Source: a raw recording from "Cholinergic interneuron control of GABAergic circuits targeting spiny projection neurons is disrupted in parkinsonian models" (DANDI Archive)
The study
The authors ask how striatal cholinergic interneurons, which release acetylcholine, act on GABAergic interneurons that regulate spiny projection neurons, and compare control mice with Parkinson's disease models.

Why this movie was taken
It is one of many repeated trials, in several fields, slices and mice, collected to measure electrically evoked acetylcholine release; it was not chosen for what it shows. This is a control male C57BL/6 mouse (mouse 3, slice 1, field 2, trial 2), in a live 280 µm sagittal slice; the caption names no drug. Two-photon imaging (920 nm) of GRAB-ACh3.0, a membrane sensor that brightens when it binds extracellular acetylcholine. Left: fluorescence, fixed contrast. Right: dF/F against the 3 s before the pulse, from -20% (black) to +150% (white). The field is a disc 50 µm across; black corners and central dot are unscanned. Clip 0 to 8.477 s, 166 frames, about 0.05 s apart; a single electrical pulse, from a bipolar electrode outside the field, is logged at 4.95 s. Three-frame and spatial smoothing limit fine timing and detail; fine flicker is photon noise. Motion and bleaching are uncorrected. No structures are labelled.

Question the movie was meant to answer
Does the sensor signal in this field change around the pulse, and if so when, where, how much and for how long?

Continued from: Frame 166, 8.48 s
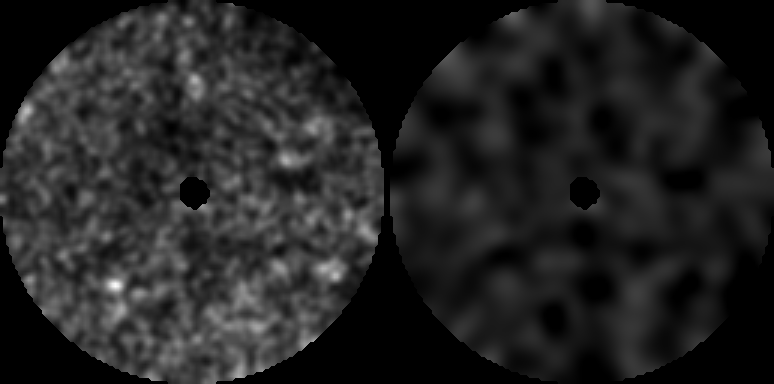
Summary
Striatal cholinergic axons release acetylcholine into a dense neuropil, where GRAB-ACh3.0 on cell membranes reports it. From 0 to about 4.8 s the tissue was mostly quiet: weak dF/F patches came and went, any steady tone was hidden in the baseline, and fluorescence sagged by about 7%, probably from bleaching. A small rise at 1.8-2.2 s, about 50% in one patch and 4 points across the field, may have been spontaneous release. Around the pulse logged at 4.95 s, acetylcholine rose across nearly the whole field. The signal was faint at 4.88 s and clear at 4.93 s, because smoothing spreads it backward in time. The centre led the rim, but other fields show the same pattern, so scan order explains it. With no other front visible, many scattered release sites probably fired almost together.

The field average peaked at 64% at 5.03 s, fell from 5.09 s, halved every 0.15 s and reached its pre-pulse level by about 5.9 s. Diffusion, acetylcholinesterase and sensor unbinding probably all shape this decay. No second release appeared through 8.48 s.

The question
Yes: the sensor signal rises strongly once around the pulse, across almost the whole field. It climbs from 4.88-4.93 s and peaks at 5.03 s, at 64% on average, with half the field between about 50 and 77% and the strongest patches at 110-120%. About a third of the height remains at 5.29 s and 7% at 5.60 s; the return is complete about 1 s after the logged pulse. The lower half responds more than the upper half (about 77% against 58%), and the sensor-poor area above the centre and a ring-shaped profile respond less.

The movie answers clearly that there is a response, and about when, how much and how long. It answers only partly on exact latency and fine location, because of smoothing, scan order and noise. Other control fields peaked anywhere from 15 to 81%, so one trial cannot show what is typical, which axons released or any difference from Parkinson's models.

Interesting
1. Possible spontaneous release (1.80-2.2 s). A patch right of the centre rose to about 50% and stayed raised for some 0.4 s, while the whole field rose by about 4 points. Confidence is low: noise patches in other fields come close, and laser power or focus could lift the field. Long recordings without a pulse, with and without blocked action potentials, would show whether such events depend on cholinergic firing.

2. Fast, single-phase return (5.03-5.9 s). One exponential with a half-life of 0.15 s fits the decay, suggesting that release ends quickly and little acetylcholine lingers. I am confident of the quick return but not of its mechanism. In other striatal slices, a drug that inhibits acetylcholinesterase prolonged the GRAB-ACh3.0 decay [PMC13449880], so the same test here should do so if clearance matters; brief acetylcholine puffs onto sensor-expressing cells would measure the sensor's own off-rate.

3. Ring-shaped profile, about 6-7 µm across (clear at 2.98 s, partial at 8.48 s). Its rim is brighter than the neuropil at rest, yet rose by only about 22% around the peak while the field rose by 56%. It may surround a small cell profile, a large process or a capillary, and its light may come from sensor inside the cell, membrane far from release sites or autofluorescence. I am fairly sure of the weak response in this trial, but not of the identity. Averaged trials, a saturating acetylcholine puff and a z-stack with vessel dye and cell-type labels would separate these.

